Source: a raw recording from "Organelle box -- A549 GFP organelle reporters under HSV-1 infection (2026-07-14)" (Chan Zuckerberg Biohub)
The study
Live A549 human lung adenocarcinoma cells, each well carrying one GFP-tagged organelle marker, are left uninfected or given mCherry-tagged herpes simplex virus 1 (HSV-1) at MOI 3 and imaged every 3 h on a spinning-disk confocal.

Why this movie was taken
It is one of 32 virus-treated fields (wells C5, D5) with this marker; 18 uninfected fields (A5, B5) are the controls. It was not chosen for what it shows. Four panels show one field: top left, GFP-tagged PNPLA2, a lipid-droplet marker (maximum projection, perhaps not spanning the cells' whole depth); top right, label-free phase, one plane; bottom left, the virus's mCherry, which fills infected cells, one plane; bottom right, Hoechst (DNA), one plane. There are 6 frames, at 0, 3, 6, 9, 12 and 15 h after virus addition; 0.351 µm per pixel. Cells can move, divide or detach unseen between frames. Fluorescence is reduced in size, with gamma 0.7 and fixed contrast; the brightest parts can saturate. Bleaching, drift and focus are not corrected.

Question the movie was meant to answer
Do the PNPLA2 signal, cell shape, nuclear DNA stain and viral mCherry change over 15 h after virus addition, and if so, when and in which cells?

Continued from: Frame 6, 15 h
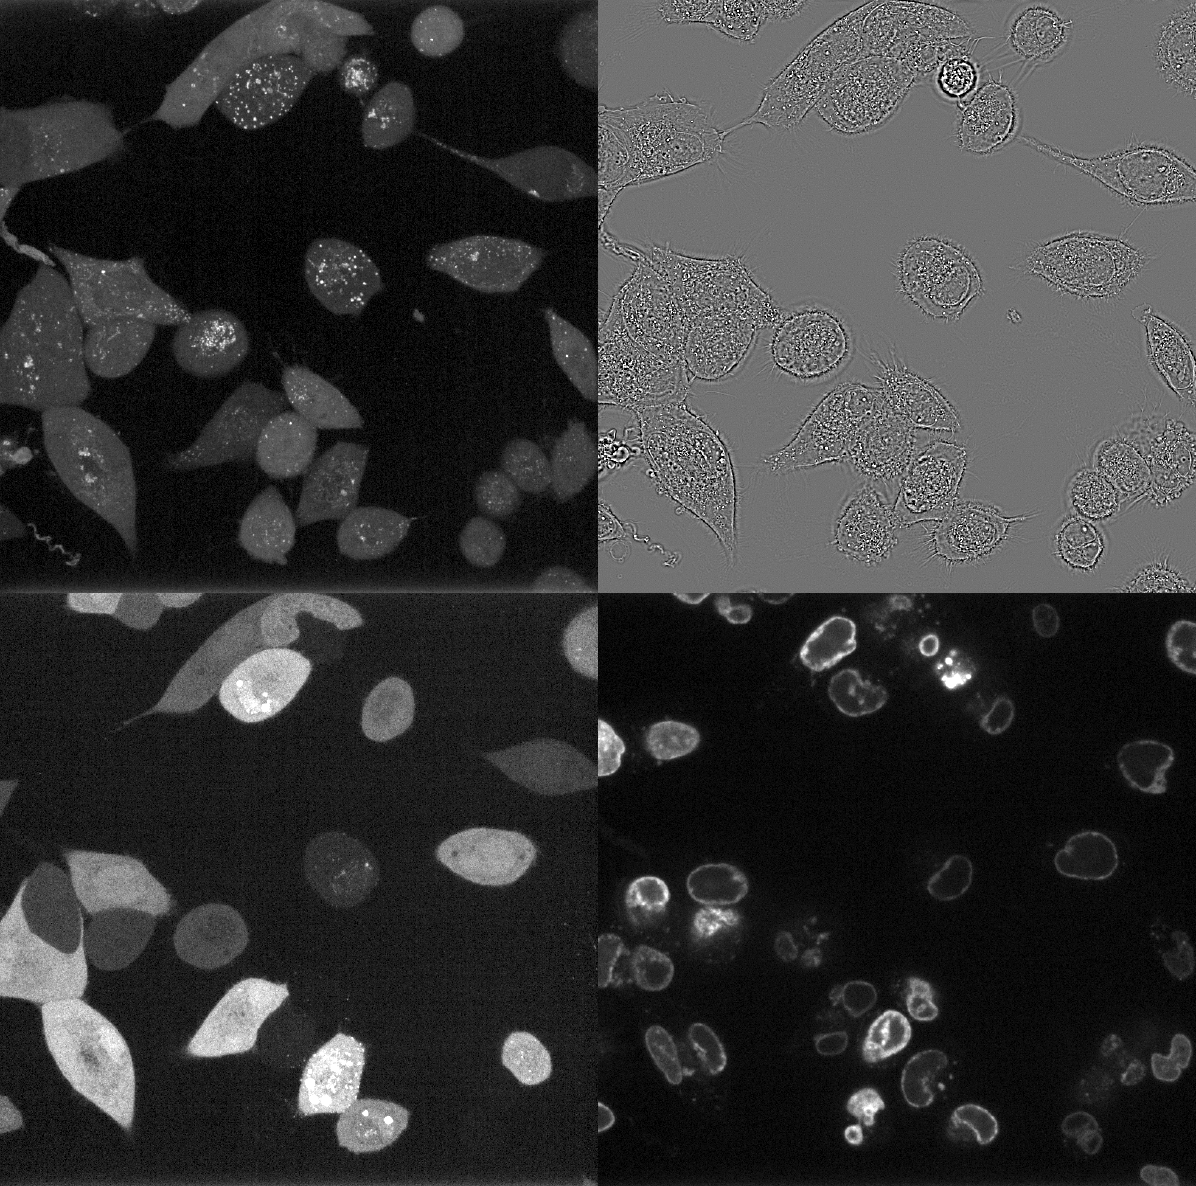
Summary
HSV-1 delivers its DNA to the nucleus, expresses genes and, from other work, builds replication compartments that displace host chromatin. No cell shows mCherry at 0 or 3 h, although some have rounded or retracted by 3 h. Reporter first appears in four cells at 6 h, in many more by 9 h, and strengthens at 12 and 15 h while late starters join. This staggered onset fits unequal progress from the initial inoculum; onset is known to vary between cells by more than 3 h under common protocols (PMC5671993). New transmission cannot be excluded.

Hoechst in many of these cells changes from a filled nucleus to a thin rim, probably as viral compartments expand. Spread upper-left cells without reporter keep filled nuclei. The spread layer becomes separate, contracted cells, its cover halving from about 65% to 33% of the field, yet some cells later re-extend. Two cells show apoptosis-like DNA breakdown without mCherry, at 3 and 6 h. No clear mitosis is seen, whereas uninfected fields contain dividing cells. PNPLA2 puncta persist in strongly positive cells, gather and sometimes redisperse, so viral expression does not require droplet clearance.

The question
Largely yes. Viral mCherry clearly changes: absent at 0–3 h, weak at 6 h, widespread at 9 h, stronger at 12–15 h. Hoechst rims accompany or precede it, detectable at 6 h and clearest from 9 to 15 h; by 15 h about half the measurable nuclei are strongly hollow, against almost none in three uninfected fields. Cell shape changes from 3 h, including in cells not yet positive, and is partly reversible; two other infected fields contract similarly while uninfected cells spread, so contraction goes with the virus. PNPLA2 puncta become sparser, but uninfected fields lose a similar share, so there is no evidence of virus-specific loss, nor of a rise like the fourfold increase in droplets reported in HSV-1-infected astrocytes (PMC8280141). Contraction, focus and bleaching still limit conclusions about amount. Bright and dim nuclei occur in both conditions, so dimness alone cannot be assigned to virus. The lowest cell's lumpy DNA was already abnormal early, weakening it as evidence of late death.

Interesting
1. Chromatin hollowing can precede clear reporter. The compact oval top cell and, less clearly, the long-tailed cell have dim-centred nuclei at 6 h without mCherry and are positive at 9 h; a left cell is hollowing at 9 h with barely detectable mCherry and clearly positive at 12 h. In later starters the two appear in the same interval. Replication may begin before reporter accumulates. Fairly sure of the order; image ICP8 and viral DNA at short intervals, with z-stacks and a replication inhibitor.

2. The long-tailed cell, recognisable by its notched nucleus, appears contracted at 9–12 h, partly cut by the field edge, but has a tail again at 15 h, while weakly mCherry-positive and rim-stained. Infected cells may retain motility. Fairly sure of the shape change, less of its cause; track actin and adhesions every few minutes, including controls.

3. Nuclear brightness at 3 h, before any reporter, goes with later onset: nearly all dim-nucleus cells that can be followed are positive by 9–12 h, while the brightest-nucleus cells turn positive only at 12–15 h or not at all. Dye efflux, DNA content or cell state might mark susceptibility. Moderate confidence in the association within this one field, low in the cause, since early viral chromatin change could also dim Hoechst; measure pre-infection dye, DNA content and reporter onset per cell, with efflux inhibitors.

